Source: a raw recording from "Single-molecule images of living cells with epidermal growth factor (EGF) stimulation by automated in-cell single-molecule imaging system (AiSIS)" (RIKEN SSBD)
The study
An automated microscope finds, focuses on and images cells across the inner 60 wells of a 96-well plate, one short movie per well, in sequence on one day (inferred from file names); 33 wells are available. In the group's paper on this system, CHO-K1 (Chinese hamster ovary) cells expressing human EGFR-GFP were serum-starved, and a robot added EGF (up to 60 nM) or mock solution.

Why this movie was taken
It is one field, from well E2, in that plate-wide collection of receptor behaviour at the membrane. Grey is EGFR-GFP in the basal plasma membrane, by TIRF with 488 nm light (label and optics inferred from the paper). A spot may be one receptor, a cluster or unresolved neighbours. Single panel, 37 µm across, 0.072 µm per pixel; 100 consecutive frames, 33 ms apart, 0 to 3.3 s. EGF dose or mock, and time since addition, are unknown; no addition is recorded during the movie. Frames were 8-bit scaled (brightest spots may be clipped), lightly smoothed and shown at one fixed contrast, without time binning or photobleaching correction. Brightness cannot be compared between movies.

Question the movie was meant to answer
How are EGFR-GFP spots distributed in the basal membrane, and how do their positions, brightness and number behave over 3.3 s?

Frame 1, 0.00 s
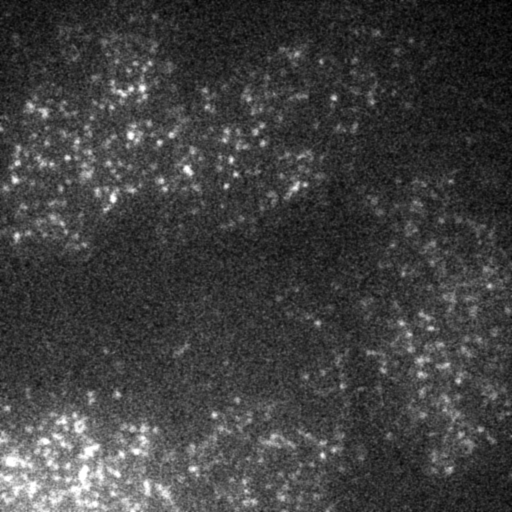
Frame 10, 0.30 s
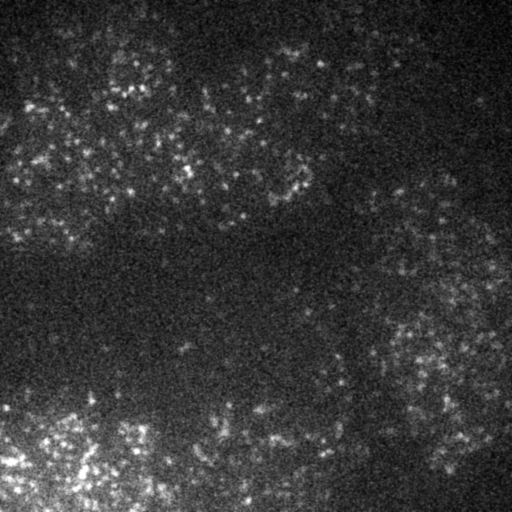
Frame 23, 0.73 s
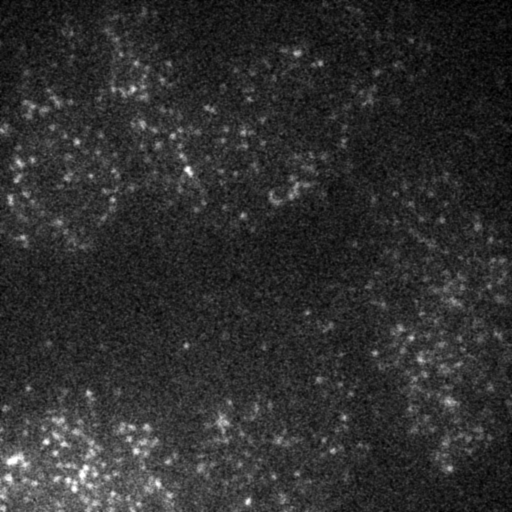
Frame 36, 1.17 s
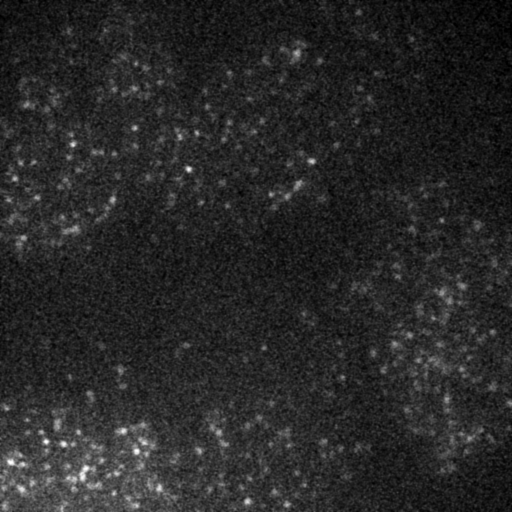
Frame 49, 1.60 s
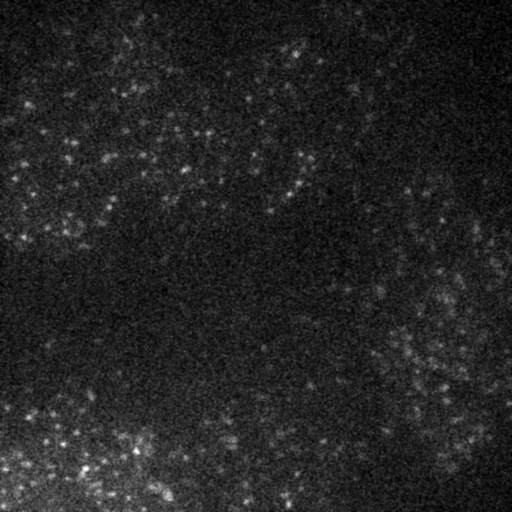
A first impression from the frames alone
The lifted-looking membrane carries several recurrently occupied receptor sites, not just one. The summary describes one recurring site here. The close-ups suggest at least three more positions that light up, go dark and light up again within a few tenths of a micrometre. One is left of the known site (about 0.5-0.7, 1.6-2.3, 2.6-2.9 and 3.1-3.3 s). One lies between those two (most sheets to 0.8 s, again near 1.2 and about 2.4-2.7 s). One is nearer the dense cell (about 0.2-0.4, 1.0-1.2, 1.8 and 2.7-2.8 s). Receptors confined to scattered contact points of otherwise raised membrane would explain a sparse, fixed set of sites. The raised membrane receives weaker excitation, so it could supply less bleached receptors. Blinking GFP stuck to glass is the main alternative.

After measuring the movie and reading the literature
Receptors keep returning to fixed, line-shaped places
In the nearly empty strip between two cells, the few fluorescent growth-factor receptors return again and again to four fixed places that look like short thin lines, and in the best-recorded line a receptor clearly moves back and forth along it, perhaps because it sits on a fine membrane fibre touching the glass.

What could not be tested comes first: no other movie, no membrane or reflection image and no certain cell-free glass were available, so neither the reader's raised membrane nor a fibre can be demonstrated.

The recurrence itself is real. All 4 of 4 sites (the known one and the reader's three) are fixed, repeatedly occupied places. They cover 3.7% of the dim zone and hold 201 of 247 strong detections; the clustering index is 28 against 1.1 for randomised positions. The same places appear in both halves of the movie, and most on-times match those the reader listed.

The sites are not points. In the pooled image they are lines 0.6 to 1.2 um long and, at three of four, only 43-58 nm SD across. Pooling could itself create a line, from a few fixed blinking emitters or from drift. Drift is at most 0.5 px, and light smoothing cannot draw a micrometre-long line. To exclude fixed emitters, I took each line's axis from one half of the movie and measured displacement in the other. Two of nine lines (K, the known site, and E, beside the dense cell) move 8 to 15 times more along than across in both halves, with adequate numbers; a third, A (left), does so with only three steps in one half. The 95% level for bright spots inside cells is about 5. The rest do not support the claim: F shows none, and B, C, D2, G and H are inconsistent or thinly sampled. Tracks crossing over 300 nm in small steps are about as frequent as inside cells (11 of 41 versus 67 of 320). So movement along a line is shown for 2 lines, likely for a third, and only suggested elsewhere.

A fluorophore stuck to glass can blink but not travel, so the reader's main alternative fails at K and E. It remains open at B and C, and is plausible for a flickering point at (264,347).

The account I favour, at about 65%, is receptor diffusion along thin processes near the glass. Narrow contacts beneath a raised cell (20%) remain possible; the haze does not decide whether a cell is above. The dark periods are unexplained: tracks do not begin or end preferentially at line ends (p = 0.34), and blinking would suffice.

The source paper pools motion over cells, removes trajectories outside the cell region, and in the passages read does not describe this. Nearly one-dimensional diffusion on cell protrusions, tracking on tubes and topography-made clusters in TIRF are known. This is an ordinary new case of a known kind.

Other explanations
1. Elongated flat contacts of a raised cell body, the reader's idea (about 20%). For: sparse fixed sites; the strip is hazier than the top-right corner (46 vs 22). Against: across SD of 43-58 nm at K, A, B, including localisation error, implies at most about 0.2 um width, narrow for a contact. Haze may come from neighbouring cells and uneven illumination.
2. Two or three fixed blinking GFPs in a row, including GFP on glass (about 10% as the general explanation; under 3% at K and E, perhaps 20-25% at B and C). For: pooling alone would draw a line, and no B or G track crosses 300 nm in small steps. Against: K and E move continuously, and the largest empty gap along them is 55 and 128 nm. A has a 383 nm gap. The point-like flickering spot J (264,347; 40 x 48 nm SD) may well be such an emitter.
3. Vesicles or tubular endosomes (about 4%). Not excluded; the to-and-fro movement is not directed transport.
4. Drift, vibration or noise (under 1%). Drift 0.5 px or less; blank control kymographs.

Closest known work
Nearest opened: PMC2518865 (passages): virus particles bound to filopodia and retraction fibres, some with almost one-dimensional diffusion set by protrusion width; it cites earlier work on EGF receptor transport along filopodia. Same: thin processes making motion nearly one-dimensional. Different: virus, much slower diffusion, HeLa cells, mostly directed movement.
PMC3183067 (passages): tracking on tubular membranes; along-axis D is accurate and transverse displacement plateaus with tube radius. Different: lipid and membrane-bound GFP on tubes and neurites.
PMC11217499 (passages): topography makes membrane proteins look clustered in TIRF, leaves localisation-free zones, and protrusions touching glass look like clusters. Different: TfR and CD59.
PMC5077179 (passages): single GFP-myosin 10, including back-and-forth movement, in filopodia; a motor, not a receptor.
PMC6076334 (passages): source system; no such structures in passages read.
PMC2171515: tried, not in the open collection; from memory, EGFR on filopodia, a lead only.
Left as new: only that EGFR-GFP shows this in this untreated-or-treated CHO-K1 field, at 2 well-sampled lines.

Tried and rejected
Random scatter plus noise: rejected. Drift or vibration: rejected. Fixed emitters: rejected at K and E, not at B or G.
Earlier anisotropy figures used axes and boxes chosen from the pooled image, with more room along than across, so they are inflated; a check replaces them and narrows the claim from all lines to 2 or 3 of 9.
One-dimensional D of 0.06-0.38 um2/s depends on a 0.5 um linking cap and on hand-picked lines; not relied on.
Exchange through line ends: no signal, weak power. Background decay as a test for a cell above: uninformative (0.44-0.50 in all dim regions). Less-bleached supply: occupancy by thirds rises at A (0.42, 0.73, 0.82), dips at B (0.82, 0.39, 0.61), is flat at C (0.39, 0.45, 0.42); too few emitters to infer. Field-wide elongated blobs: many inside cells too, so elongation in a time average is not by itself specific.

